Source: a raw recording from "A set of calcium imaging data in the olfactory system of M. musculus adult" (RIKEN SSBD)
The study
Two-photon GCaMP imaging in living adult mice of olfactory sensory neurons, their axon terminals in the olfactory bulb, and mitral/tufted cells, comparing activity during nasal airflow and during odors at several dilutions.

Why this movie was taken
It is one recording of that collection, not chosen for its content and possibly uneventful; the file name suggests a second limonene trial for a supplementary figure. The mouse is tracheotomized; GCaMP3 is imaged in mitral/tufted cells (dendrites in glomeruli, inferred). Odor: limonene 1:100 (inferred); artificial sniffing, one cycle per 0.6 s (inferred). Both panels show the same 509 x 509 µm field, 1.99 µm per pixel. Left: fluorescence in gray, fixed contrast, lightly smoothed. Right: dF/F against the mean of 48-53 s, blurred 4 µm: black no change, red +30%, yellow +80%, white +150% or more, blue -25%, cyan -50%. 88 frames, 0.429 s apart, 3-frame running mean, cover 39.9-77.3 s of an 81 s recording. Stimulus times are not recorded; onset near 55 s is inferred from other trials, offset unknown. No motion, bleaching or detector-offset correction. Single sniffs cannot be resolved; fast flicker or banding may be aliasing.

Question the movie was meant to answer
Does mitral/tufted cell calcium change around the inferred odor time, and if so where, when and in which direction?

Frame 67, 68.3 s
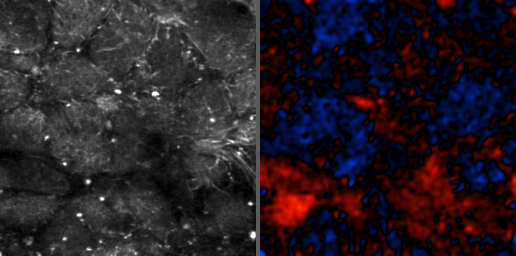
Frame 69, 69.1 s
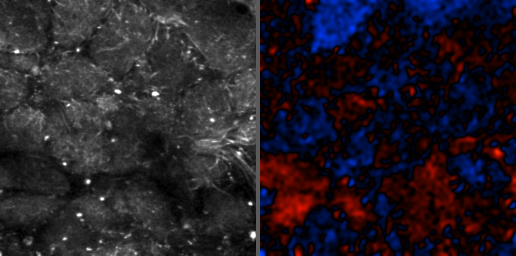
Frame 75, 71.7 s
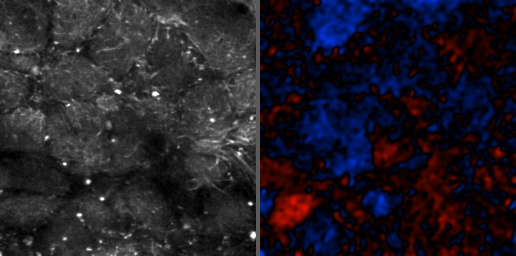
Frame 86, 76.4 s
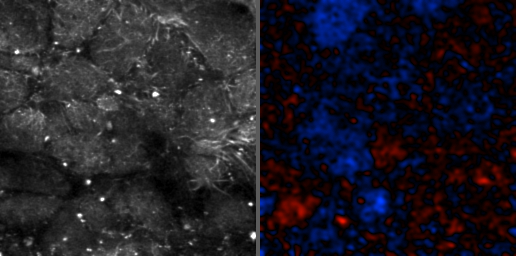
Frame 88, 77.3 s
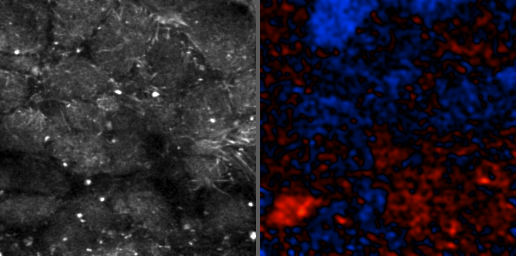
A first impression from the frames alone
A glomerulus excited throughout the odor flips to sharply outlined suppression that barely recovers in about 9 s. Seen: tufts peak near +53% at 56.7 s and are still about +12% at 67.4 s. They reach about -7% at 68.3 s and -13% at 69.1 s, then stay at -11 to -16% to the end. The dip fills the same outline as the excitation. The notes report the same overshoot in two repeat trials. Established: indicator decay can only return toward baseline, so it cannot make an undershoot. Inference: either sensory neurons adapted by limonene answer each airflow pulse less, or local inhibition or an intrinsic afterhyperpolarization outlasts the odor. The near-flat plateau is unusual for a simple decaying after-effect. It implies that the pre-odor baseline carried removable, airflow-driven calcium.

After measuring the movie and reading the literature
Odor-excited glomerulus drops below baseline after odor ends
When limonene ends, one cluster of nerve-cell branches in the mouse smell center that the odor had excited drops about 13-18% below its resting glow and stays there for at least 8 seconds in 3 of 3 trials; why it does so was not tested.

What cannot be settled comes first: no terminal imaging, blank trial, sniff trace or z-stack exists for this field, so the cause of the effect is untested.

What is seen is clear. In 3 of 3 limonene trials of one field, the mitral/tufted dendrites of the upper-left glomerulus are excited for about 12 s, and when the response ends the signal passes through rest within about a second. It settles 13% (colour panel) to 18% (gray panel) below the pre-odor level until the movie ends. The processed movie did not create this: using only every third frame, which removes the overlap of the running mean, all post-odor values lie below all pre-odor values. The gray panel's black level can inflate the size but not the sign. Drift is a fraction of a pixel, texture is kept, and unresponsive glomeruli stay within 2%. The excerpt ends at 77.3 s, so recovery has only a lower limit, about 34 s.

The effect is local but not exclusive. Nineteen of 70 excited patches undershoot in all trials, mostly in this glomerulus and one at the top edge, against 1 of 59 unexcited patches. Most excited tissue does not. Patches with stronger excitation tend to end lower (rho -0.55), yet the most excited core barely undershoots and one glomerulus stays elevated.

The reader inferred that resting calcium here is partly airflow-driven. The glomerulus does carry a 0.65-0.66 Hz rhythm matching the alias of 0.6 s sniffs, absent in unresponsive glomeruli and still present after odor. It is weaker after odor in 3 of 3 trials, and in 21 of 21 undershooting rhythmic patches. Against this, it was already weakening before odor in 3 of 3 trials, 19 of 26 other rhythmic patches also fell, and the odor-suppressed glomerulus sits below baseline with a nearly unchanged rhythm. Reduced sniff drive is thus plausible, not established.

Adapted sensory neurons (about 45%), inhibition outlasting the odor (30%) and intrinsic after-effects (12%) all remain. Print is divided: habituation attributed to the periphery (PMC4585128) and M/T suppression with reduced glutamate (PMC8059884), against output adapting more than input (PMC8474650).

The nearest paper, PMC8474650, shows M/T glomeruli that reverse sign between odor pulses. Left as new is a near-flat plateau below rest in clean air after one long odor. The probable source paper, whose Fig S4 may plot these traces, could not be opened, so even that may already be printed.

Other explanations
1. Bulbar inhibition outlasting the odor, about 30%. For: local; output adapts more than input in PMC8474650. It would also weaken sniff-locked calcium, so the rhythm cannot exclude it. Against: must hold near-flat for 8 s without its trigger.
2. Intrinsic afterhyperpolarization or activity-dependent depression of M/T cells, about 12%. For: among 70 excited patches, stronger excitation goes with a lower post level, rho -0.55 (patches not independent). Against: the most strongly excited core (+1.14) reaches only -0.03 to -0.04 and the lower-left glomerulus (+0.62) stays elevated.
3. Vascular change absorbing light over the active glomerulus, about 4%: would not by itself cut a rhythm normalised to its own mean, but that cut is modest and confounded. Not tested.
4. Focus shift, drift, bleaching or detector offset, about 4%: sharp outline, kept texture, flat unresponsive glomeruli, same in 3 of 3, and F0 relative to unresponsive tissue returns (1.516, 1.505, 1.482). No z-stack.
5. Airflow stopped at offset, <3%: rhythm continues.
6. Baseline drift: early activity +3.7 to +6.9% above reference; contributes little to a 1 s step at offset. Other, about 2%.

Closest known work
Nearest: PMC8474650 (opened passages). Two-photon M/T glomeruli, repeated 3 s odors: 438/500 measurements return to baseline, 18/500 change polarity across pulses, 9/500 suppressed, 2/500 off-activity then suppression. Same: sign reversal in single M/T glomeruli. Differs: reversal between odor pulses rather than a plateau in clean air; assigned to the bulb. Left as new: a near-flat plateau of at least 8 s below baseline after one long odor in an excited glomerulus.
PMC8059884 (opened passages): biphasic glutamate signals in 3.5% of glomerulus-odor pairs; M/T suppression nearly always with reduced glutamate. Differs: suppression scored only to 0.5 s after offset.
PMC4585128 (opened passages): 30 s odor reduces later GCaMP2 responses, recovered by about 6 min. Differs: odor responses, not resting fluorescence.
PMC13116878 (opened passages): basal glomerular calcium depends partly on nasal airflow; no post-odor undershoot in passages read.
PMC3610170 and PMC5719977, opened passages: M/T dynamics and adaptation; no matching undershoot in passages read. PMC4219419, PMC11908152, PMC8275716: word searches returned no match.

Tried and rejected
Rejected: airflow stop at offset (rhythm persists); global dimming; drift, focus, saturation, duplicate frames; running-average artefact (every-third-frame test); rundown between trials. Withdrawn: my earlier statement that undershoot does not follow excitation; regions disagree but patches correlate, rho -0.55. Weakened: the rhythm drop, because of the pre-odor decline. Not used as proof: early map versus post map -0.42 and pre-odor variability versus post map rho -0.34, confounded by brightness and shared noise. Recovery time: lower limit only.

